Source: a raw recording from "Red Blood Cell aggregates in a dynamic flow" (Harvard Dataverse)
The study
The authors film human red blood cells in their own plasma, sheared in a microchannel by a co-flowing second fluid, and detect and size the aggregates automatically. The collection covers two samples (#6 at 23 °C, #11 at 37 °C, so sample and temperature are confounded), three hematocrits and five flow rates, one recording each.

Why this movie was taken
It is one condition of that series: sample #6, 5% hematocrit, 23 °C, 20 µL/hr, listed shear rate 19.3/s. Transmitted light, 20X, cropped to the blood layer (inferred: entraining fluid above, wall below; flow right to left). Only the processed video exists. The tint is not a stain or a cell identity: it codes detected size in each frame, blue small, green medium, red large (order inferred, limits unknown). Small black circles appear to mark centroids. Touching or overlapping cells can be tinted as one object, so a colour change need not mean binding or break-up. Motionless specks are probably dirt. 60 frames, 0.125 s apart, 0 to 7.4 s (subsampled from 160 frames/s); about 0.54 µm/pixel (inferred). Cells move more than their own diameter between frames, so individuals may not be trackable. Time since flow onset is unknown; no stimulus is recorded.

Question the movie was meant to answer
At this hematocrit and flow rate, what sizes of red cell objects does the detection mark, and how do their number, size and position vary over the recording?

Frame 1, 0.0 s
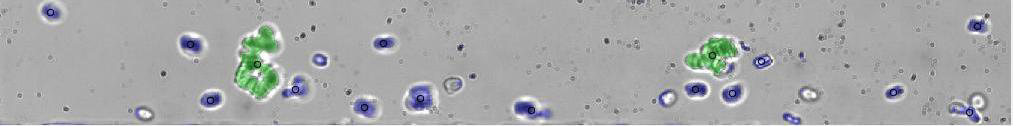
These are human red blood cells suspended in their own plasma, carried along a microchannel wall and sheared by a second fluid flowing beside them. In plasma, fibrinogen and other large proteins are known to draw red cells together, by bridging their membranes or by depletion forces, typically into face-to-face stacks called rouleaux. The attraction is weak and reversible: collisions in the flow build aggregates, while shear pulls them apart. This recording samples that balance at 5% hematocrit, where encounters should be fairly infrequent, and at a listed 19.3/s, a shear at which aggregates in other blood studies are often partly dispersed.

At this moment the layer is mostly dispersed, with small-class objects, many about one cell across, scattered around two medium-class clusters and no large-class object. The cluster in the close-up, roughly 40 µm across the flow, contains many cells; its lobes and closely spaced internal edges suggest short stacks joined at angles, with an open gap between them. That irregular form probably reflects branching rouleaux, though cells overlapping in depth could look similar. More of the cells lie in the half nearer the inferred wall. One frame cannot show whether the clusters are growing, breaking or simply passing through intact.

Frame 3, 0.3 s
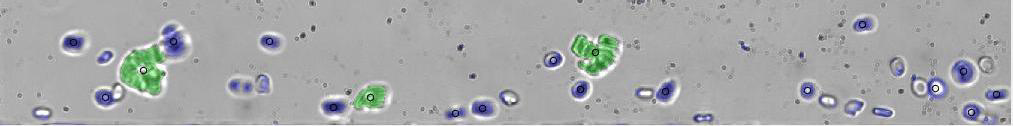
The two large clusters are carried downstream as coherent bodies, roughly 30 µm every 0.125 s, while shear reorients and deforms them. The downstream cluster's upper lobe lags the rest by about 10 µm, drawing the pair diagonally apart until detection tints them separately. This could be a weak junction giving way, but the lobe is blurred and still seems to adjoin the body, so it may simply lie at another depth. The upstream cluster opens from a compact mass into a fan of short, banded stacks, which suits rouleaux joined at angles.

Cells at similar distances from the wall travel at very different speeds, so velocity probably also varies through the channel depth. One small cell apparently crosses the downstream cluster and emerges ahead of it uncaptured, suggesting that some apparent contacts are only overlaps. The new medium-class object is a slow, striped short stack already present; it changes size class with little visible growth.

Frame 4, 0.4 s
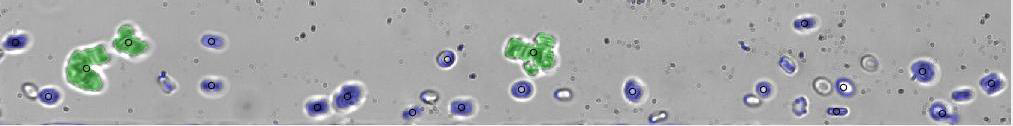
The downstream pair keeps stretching: the lobe drops back about another 5 µm relative to the body and now stands as a separate medium-class aggregate. Its several projections suggest a multicellular piece that has rotated to show more of itself; this gain in apparent size need not mean that it captured cells. Though it lies farther from the wall, the lobe moves more slowly than the body, the opposite of what cross-stream shear near the wall alone should produce. It probably rides in slower plasma at another depth. A bright margin separates it from the body's remaining arm, so detachment is plausible, but the frames do not prove a broken junction.

The upstream aggregate opens further into arms at angles yet travels as one unit, suggesting that its rouleau junctions bend without failing. The short stack near the wall returns to small class as it gains about 4 µm on the cell ahead, strengthening the view that its earlier class change was not growth.

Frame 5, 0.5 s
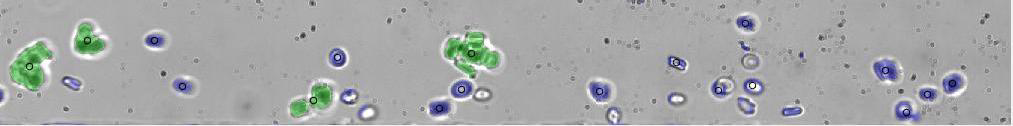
The downstream lobe and body now travel as two separate aggregates. The body moves about 30 µm and the lobe only about 22 µm, adding roughly 8 µm to their spacing and leaving clear plasma between them. They hold no lasting bond, but whether shear broke a junction or they only overlapped earlier remains open.

Near the wall, the slow short stack gains about another 4 µm on the cell ahead until detection merges them into one medium-class object. This is an encounter driven by unequal speeds; adhesion would require them to keep travelling together.

The depth explanation gains support: sharply outlined small cells, including probably the tilted one in the close-up, cover some 40–50 µm, while many broad-haloed cells cover only 15–20 µm. Slow cells probably ride nearer the channel's top or bottom surface. The upstream aggregate advances about 33 µm as one body, its splayed stacks still rearranging without clear fragmentation.

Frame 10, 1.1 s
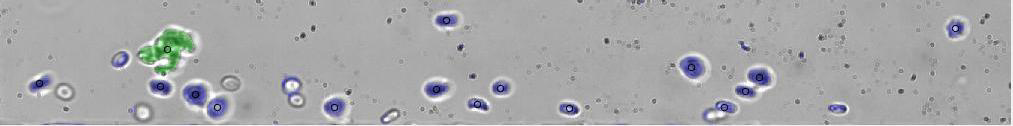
The near-wall encounter proves transient: the slow short stack moves about 14 µm per frame against 8–9 µm for the cell ahead, passes it, and leads by about 12 µm at 1.1 s. They touched or overlapped in projection without any lasting bond. The surviving aggregate advances a steady 32 µm or so per frame; its stacks splay and fold with no clear loss of cells, so its junctions withstand this shear while letting the stacks pivot.

A sharply outlined cell covering about 60 µm per frame disappears against that aggregate and apparently emerges ahead at unchanged speed. It probably passed at another depth in faster plasma, which extends the earlier estimate of fast-cell speed.

Farther upstream, a short stack alternates between round and banded, square profiles, as expected from a tumbling rouleau. The medium class falls to one object because the downstream aggregates wash out and the near-wall pair separates; neither change shows an aggregate breaking apart.

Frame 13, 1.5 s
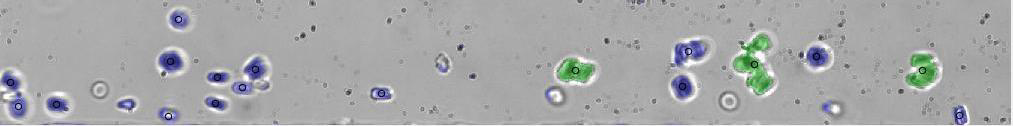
Before the old aggregate reaches the exit, it advances another 32 µm per frame and unfolds into several lobes, so its junctions still pivot under shear without clear cell loss. A small-class cell about 23 µm to its wall side keeps the same pace, as it has since 0.0 s. A bright margin separates the two in most frames, so they probably share plasma of equal speed, although a loose attachment is not excluded.

Near the wall, the slow stack's lead widens from about 12 to 23 µm by 1.4 s, further evidence that it formed no bond with the cell it passed. It turns medium class again, but through rotation, perhaps with a fast cell overlapping it, rather than evident growth.

The 1.5 s frame does not continue this flow. The cells of 1.4 s are missing from where one step would put them, and the most downstream of three new medium-class aggregates already lies about 240 µm inside the field, too far to have arrived in 0.125 s. The frame is out of sequence, so these aggregates neither assembled nor drifted in here. One is a lobed chain spanning about 30 µm across the flow; another curves around a plasma gap. Both look like branched rouleaux, but one frame cannot show whether their parts are joined.

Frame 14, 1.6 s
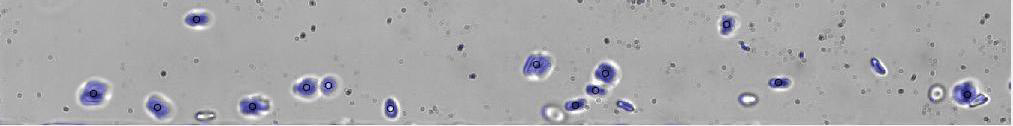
The ordinary flow resumes, two usual steps on from 1.4 s. A round cell has covered about 42 µm in the two steps, the slow stack near the wall about 26 µm and a cell far from the wall about 67 µm, each at its earlier pace. The three medium-class aggregates of 1.5 s have therefore not dispersed in 0.125 s; that frame belongs to another moment. The older aggregate has simply washed out.

The slow stack now leads the cell it passed by about 34 µm and is small class again, with no sign that it lost cells, so its last class change was also rotation or overlap. The plasma now passing carries only small-class objects, single cells and probably short stacks, mostly in the half nearer the wall. At 5% hematocrit, aggregates apparently arrive unevenly, so a medium-class count depends on which stretch of blood is in view.

The narrow dark bridge to the chain's upper lobe at 1.5 s coincides with a motionless speck that remains here, itself tinted small class. Debris can thus link objects in the detection or be marked as one.

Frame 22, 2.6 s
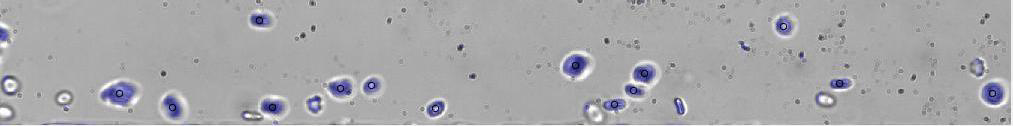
The flow brings aggregates into view again up to 2.5 s, and the contacts it brings are mostly passing ones. A short stack moving about 17 µm per frame is overtaken by a faster one moving about 27 µm. They share one medium-class object at 2.0 and 2.1 s, then part at essentially unchanged speeds. A lasting bond would have forced a common speed, so these red cells probably slid past at different depths.

Behind them, five single cells or short stacks keep different paces, roughly 17 to 27 µm per frame, and change partners in projection. The second, at about 21 µm, is tinted with a neighbour at 2.3 s and with a slower object at 2.4 and 2.5 s; the last two share an object until 2.4 s and are apart by 2.5 s. These class changes report passing, not binding or break-up.

The aggregates' absence at 2.6 s is not dispersal. Its cells lie midway between their positions at 1.4 and 1.6 s, so this frame is the missing 1.5 s moment, shown late. What the flow carried at 2.6 s is not recorded.

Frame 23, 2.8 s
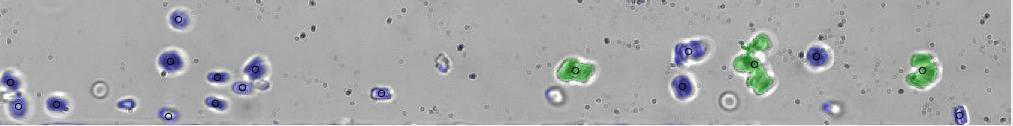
The three medium-class aggregates did not form in the last 0.125 s: the flow has carried them on from 2.5 s in two ordinary steps. The downstream aggregate has moved about 57 µm, and the C-shaped cluster, then cut by the upstream edge, about 44 µm. The picture is the same one labelled 1.5 s, and its cells fit here, between 2.5 and 2.9 s.

The lobed chain is largely a chance alignment. At 2.5 s its upper lobe was a separate small-class object trailing the middle one by about 13 µm. Since then the upper, middle and lower lobes have covered about 49, 42 and 33 µm, so unequal plasma speeds bring them into line. The middle and lower lobes meet broadly in projection, and the upper connects mainly through the stationary speck, with bright plasma beside it. The detected object overstates any true aggregate.

Farther downstream, two small cells have kept nearly the same spacing, about 7 µm along the flow, since 1.4 s. They may be weakly bound or merely share a depth and speed, which projection cannot distinguish.

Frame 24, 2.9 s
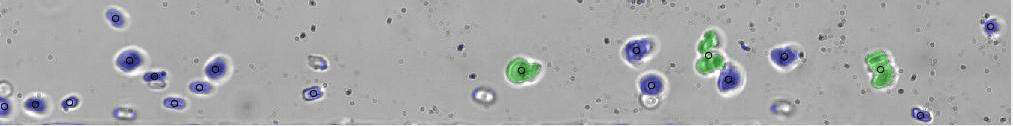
The lobed chain is shearing apart: its lower lobe falls behind and detection now tints it as a separate small-class object. The upper lobe advances roughly 27 µm, the middle about 22 µm and the lower only about 17–19 µm, a gradient that shear should produce because plasma nearer the wall moves more slowly. These are close to the speeds the same objects had before they lined up, so unbound cells or short stacks sliding past one another, probably at different depths, explain the change better than a junction yielding. The lower lobe now looks like one dark cell still close to the middle one. The upper lobe has left the speck behind and meets the middle directly in projection, but its faster pace argues against a bond.

The C-shaped cluster advances about 22 µm as one body, narrowing as its banded stacks swing, without clear cell loss.

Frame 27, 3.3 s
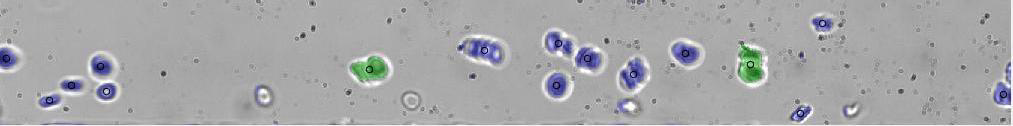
The lobed chain comes apart: what detection first counted as one aggregate is now three small-class objects. The upper lobe advances about 27 µm per frame, the middle 20–23 µm and the lower about 17 µm, so plasma opens clearly between middle and lower, while upper and middle separate more narrowly. Each lobe thus leaves at nearly the pace it arrived with. No junction held them to a common speed, and none need have existed; the chain was most likely single cells or short stacks overtaking one another at different depths.

The C-shaped cluster contrasts with this, advancing about 23 µm per frame as one body while its open side closes, as expected of stacks pivoting at junctions that hold. The downstream aggregate turns small class at 3.0 s and medium again at 3.1 s, probably by tumbling. A neighbouring small-class object unfolds into a banded stack roughly 20 µm long, so small class includes multicellular rouleaux.

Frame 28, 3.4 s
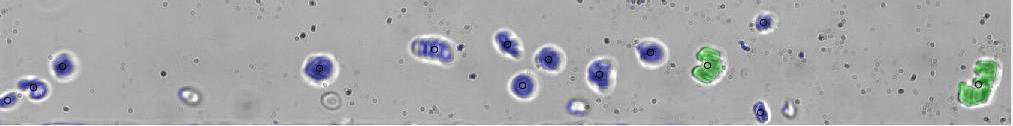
The C-shaped cluster holds together while its stacks keep rearranging. It advances another 23 µm or so as one body, rounding from a tall, pinched profile into a fan of closely spaced bands, probably red cells turning edge-on at junctions that pivot. The narrow projection it carried at 3.3 s stays behind at exactly the same spot and is now tinted small class, so the cluster has passed stationary debris rather than shed a cell.

The chain's former lobes continue apart at about 26, 21 and 18 µm per frame, widening both gaps and confirming that no lasting bond links them. The downstream aggregate returns to small class as a compact, rounded body still moving 27 µm per frame. With no visible fragment, tumbling explains this better than break-up.

The new medium-class aggregate, two banded lobes meeting at an angle, was already partly visible at the upstream edge and has simply been carried in.

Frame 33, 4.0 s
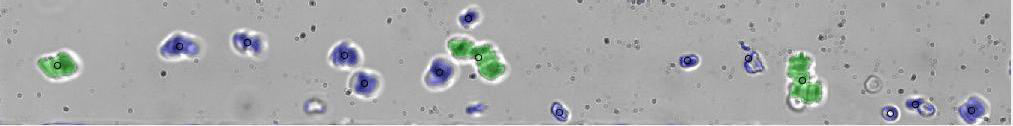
The C-shaped cluster is overtaking a slower cell or short stack, and at 4.0 s detection joins them as one medium-class object. The cluster advances about 23 µm per frame against roughly 20 µm for its neighbour, so the gap closes gradually through unequal plasma speeds. They now adjoin, but capture would require a shared speed afterward.

Another close contact leaves no bond: the chain's former middle lobe, at about 22 µm per frame, draws alongside a cell moving 17 µm. Their outlines meet around 3.6–3.8 s, then the faster one pulls about 11 µm ahead, neither slowing. Sharply outlined cells covering 50–65 µm per frame also cross behind or in front of the upstream aggregate, probably at faster depths.

That aggregate moves about 19 µm per frame as one body while its two stacks pivot. The downstream aggregate alternates between rounded and two-lobed profiles after returning to medium class, strengthening the tumbling explanation rather than showing growth.

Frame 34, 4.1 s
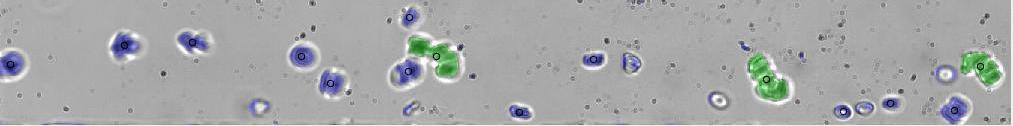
The upstream aggregate keeps its two stacks together while shear turns it. Its stack farther from the wall advances about 22 µm against 18 µm for the nearer one, so the upright body tilts into an oblique bend with no visible fragment. This matches plasma moving faster away from the wall, with a junction that pivots rather than yields.

The ring-shaped cell against its wall-facing side was not bound to it: it probably reappears about 41 µm downstream, roughly twice the aggregate's step, having slid past at another depth.

The C-shaped cluster and the neighbour joined to it at 4.0 s advance about 24 and 22 µm, still adjoining. That difference is too small to tell capture from passing. The cluster also gains some 7 µm on a second, slower cell, now nearly overlapping in projection.

The downstream aggregate turns small class as it rounds and reaches the exit, through tumbling or clipping rather than evident break-up. The new medium-class object has been carried in upstream.

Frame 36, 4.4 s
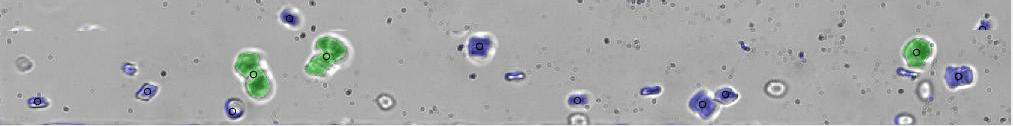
The red cells continue as before to 4.3 s, and the abrupt turnover at 4.4 s is not dispersal or new assembly. A small cell far from the wall takes its usual step of about 32 µm, yet below it the aggregates and slow cells expected 20–25 µm downstream are missing. Severed halo tops remain where two of those cells should be, and another cell ends in a straight cut. Only the strip farthest from the wall continues the 4.3 s flow; the rest comes from another moment. The frame's object count does not describe one blood sample.

Before the splice, the C-shaped cluster reopens toward the neighbour it adjoins; they move at about 22–24 µm, leaving capture unresolved. The second, slower cell changes pace: after more than a second at about 17 µm per frame, it covers about 22 µm as the cluster closes in behind it. The approaching cluster may be pushing it, directly or through the plasma between them, or it may have entered faster plasma; a matched speed over one step does not show a bond.

The upstream two-stack aggregate keeps tilting, its outer stack moving about 20 µm against 18 µm for the inner. The newest aggregate changes from an arch to three lobes at about 24 µm, while a ring-shaped cell beside it races nearly 60 µm ahead, evidently unbound.

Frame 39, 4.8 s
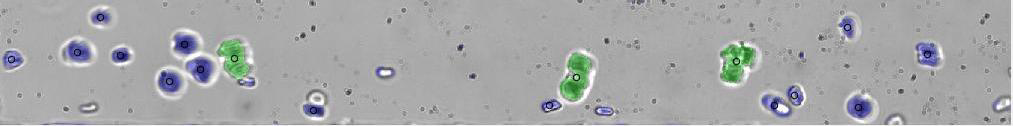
The red cells continue their ordinary flow, and 4.4 s was an interruption. The far-wall cell and the clipped cell upstream both step on smoothly to 4.5 s, and a severed halo top fits a cell about 31 µm downstream, strengthening the splice reading.

The C-shaped cluster's encounter ends without capture of its first neighbour. That neighbour and the second, slower cell are tinted together at 4.5 s as a two-lobed medium-class object just ahead of the cluster, then separate. The neighbour, now at 26–28 µm per frame, passes the other and leads it by about 9 µm by 4.8 s, so this is a passing, not an aggregate breaking. The second cell now moves 22–23 µm, the cluster's own pace, and keeps about 17 µm ahead of it. Being pushed, entering faster plasma or weak adhesion could each explain this; a bright margin lies between them. A cell covering about 51 µm per frame crosses between the two in projection, probably at another depth.

Farther upstream, the two-stack aggregate that was tilting now swings back: its wall-side stack moves about 22 µm against 16–19 µm for the outer. Cross-stream shear alone should do the opposite, so it is probably tumbling in depth. Near the wall, a stack moving 10 µm turns small class once two faster cells pass, without evident break-up.

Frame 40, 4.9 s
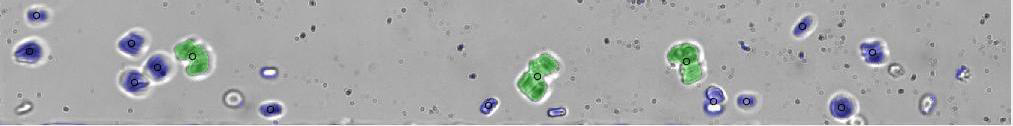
The two-stack aggregate in the close-up continues its swing and stays joined. Its wall-side stack advances about 22 µm against 18–19 µm for the outer one, and the plasma notch between them shifts from the downstream to the upstream side. The stacks thus fold the other way without a visible fragment, supporting a pivoting junction and tumbling partly in depth. The next aggregate upstream opens from a compact mass into two lobes while advancing 27 µm, probably by turning rather than growing.

The C-shaped cluster's former neighbour keeps pulling away, at about 28 µm, stretching its lead over the second cell from roughly 9 to 14 µm. That second cell still matches the cluster's pace to within about 1 µm, with a bright margin between them, and it closes on a third object moving about 18 µm; this is proximity, not capture. Near the wall, a sharply outlined cell moving about 44 µm draws level with a ring-shaped one moving about 38 µm. Detection marks them as one small-class object while both leave behind a slower cell moving about 13 µm, so shared tint again needs no bond.

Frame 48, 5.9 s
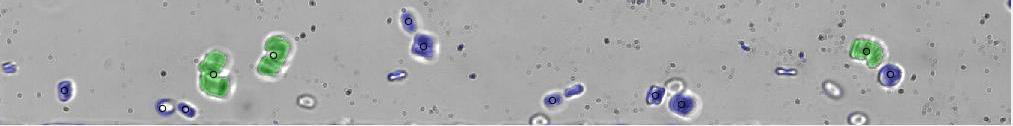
The two mid-channel aggregates stay whole for a full second of shear, while every pass completed around them leaves no bond. The one nearer the wall averages about 22 µm per frame and rocks: its outer stack swings ahead until 5.5 s, then falls back level, with no visible fragment. Its neighbour, at about 27 µm, bends and unfolds while closing their separation from roughly 79 to 32 µm, setting up a possible encounter.

The C-shaped cluster stays in one piece to the exit at 5.4 s. The cell running just ahead of it draws away, from about 18 to 27 µm by 5.3 s, so no bond held them; that cell also overtakes a slower one with which it shared a medium-class object at 5.0 s. A cell moving about 43 µm per frame is tinted with the leading mid-channel aggregate at 5.4 s, then emerges ahead at unchanged speed. Two cells moving about 65 µm likewise cross the second aggregate.

The regrouping at 5.6 s is not real: that frame fits between 4.3 and 4.5 s and is the missing 4.4 s moment, shown late. By 5.9 s, a square stack that had gained about 4 µm per frame on a tilted cell has nearly caught it. The upstream medium-class aggregate was carried in; its change from round to banded suggests tumbling.

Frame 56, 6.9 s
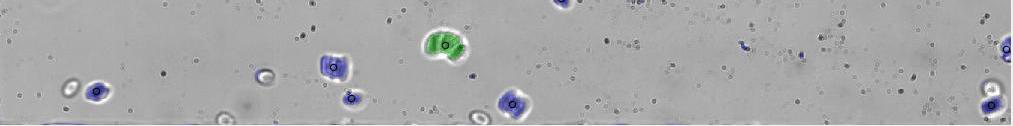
The expected encounter happens, but the flow removes the pair before its outcome is clear. The outer aggregate, advancing about 28 µm per frame, closes on the inner one at 21–23 µm until their lobes adjoin at 6.4 s. Detection counts them as one object, still medium class, so joining need not change size class. They are leaving the field by 6.5 s, with no common speed established.

The aggregate upstream stays whole at 27–29 µm per frame, its stacks repeatedly folding between arched and rounded profiles. A short stack beside it alternates between round and banded profiles, as a tumbling rouleau should, and passes at a steady 37 µm. Its course is nearer the wall, so it probably rides in faster plasma at another depth.

The square stack never catches the tilted cell. The stack holds about 30 µm per frame, while the cell speeds up from about 29 to 34 µm as it edges away from the wall; they stay about 8 µm apart until 6.3 s and then separate. Such a gradual gain suggests drift into faster plasma, so their time together needs no adhesion.

The medium-class count falls to one through washout, not dispersal.

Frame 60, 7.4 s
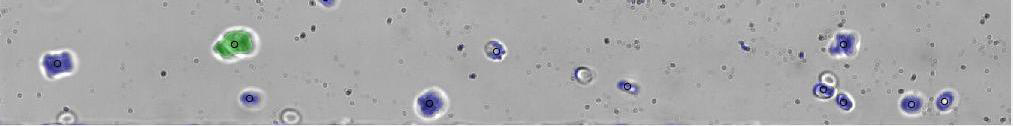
The red cells that meet here slide past one another, while the established aggregates hold and rotate. In the incoming group, a ring-shaped cell moving about 62 µm per frame overtakes one moving 49 µm. They share a single object at 7.1 s, then part at unchanged speeds, the faster leading by about 23 µm. Closer to the wall, a cell moving about 43 µm passes another at 33 µm just as cleanly around 7.3 s. Different depths probably keep these cells from real contact.

The medium-class aggregate advances a steady 28 µm, unfolding from a rounded body into two lobes and closing again without a visible fragment. The short stack ahead, at 37 µm, turns from square to round and back, as a tumbling rouleau should.

Inflow alone accounts for the extra small-class objects. No capture is established at any point in this recording, so size-class changes mostly reflect transport, rotation and overlap, plus misordered frames.

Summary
Human red cells in plasma adhere weakly and reversibly, typically as rouleaux; flow can bring cells together and shear can part them. Here the blood was mostly dispersed, with a few compact aggregates carried through. The aggregates rotated, bent and unfolded without visible fragments: the C-shaped cluster from 2.8 s to its exit at 5.4 s, the two-stack aggregate across 4.9–5.9 s, and the last one to 7.4 s. Other detected groups came apart. The lobed chain (2.8–3.3 s) and the two-lobed object of 4.5 s were cells or short stacks overtaking one another: they had been separate before. Only for the downstream pair, parted by 0.5 s, does a yielding junction remain equally possible.

Most completed passes left speeds unchanged and no bond. The C-shaped cluster's meetings ended without capture: its first neighbour pulled ahead by 4.8 s, and a second cell, which sped up from about 17 to 22 µm per frame as the cluster closed in, drew away by 5.3 s. The aggregate pair at 6.4 s left unresolved. No capture was established.

Four frames are misplaced. The 1.5 s frame repeats 2.8 s, and 2.6 s shows the true 1.5 s moment; 4.4 s is mostly a copy of 5.8 s beneath a strip of the true frame, and 5.6 s shows the true 4.4 s moment. Abrupt turnover there is not biology.

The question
Partly answered. Detection marks mostly small-class objects, from about 6 to 20 with centroids; they average about 16 up to 2.5 s and 8 after 6 s. Medium-class objects number zero to five, with none between the old aggregate's exit and the next arrivals (the moments of 1.5–1.6 s). No large-class object appears. Medium objects lie mainly in mid-layer, sometimes farther from the wall (7.4 s); about 70% of small ones lie in the wall-side half. Numbers vary mainly through inflow and washout.

Class is not cell number: a banded stack about 20 µm long is small class (3.3 s), rotation and overlap change class, and some ring-shaped cells are unmarked (7.4 s). A companion study describes a channel 60 µm deep and reports overlap of aggregates in different planes (PMC6053157), which fits the many passings here. Time trends should omit 1.5, 2.6, 4.4 and 5.6 s, or put the two displaced frames back. One recording cannot show an effect of hematocrit, flow or temperature.

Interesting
1. Rouleau junctions may act as hinges. Stacks swung through large angles yet stayed together, notably at 2.8–5.4 s and 4.9–5.9 s. Sliding membrane contacts might allow this; one model proposes that fibrinogen bridges drift along the membranes as cells slide (PMC9763627). Confidence is moderate, because depth is unresolved. Fast three-dimensional imaging, with fibrinogen or dextran varied, would test it.

2. The fastest objects, at 45–65 µm per frame, were mostly sharply outlined single cells; followed aggregates moved about 18–33 µm. Aggregates may have settled toward slower plasma, or few may have been sampled. The speed difference is clear; settling is a guess. Depth-resolved velocimetry, with the channel inverted or the plasma density-matched, would test it.

3. Cells and aggregates met often, yet no meeting demonstrably produced a bond. One cell matched the C-shaped cluster's speed for several frames just ahead of it, then left, so closeness and a shared speed are not enough to prove capture. Growth may be slow here, with aggregates formed upstream, or most meetings may be overlaps. Confidence is low to moderate. Tracking at the original 160 frames/s from the inlet, with depth imaging and a non-aggregating control in buffer, could measure capture per true contact.

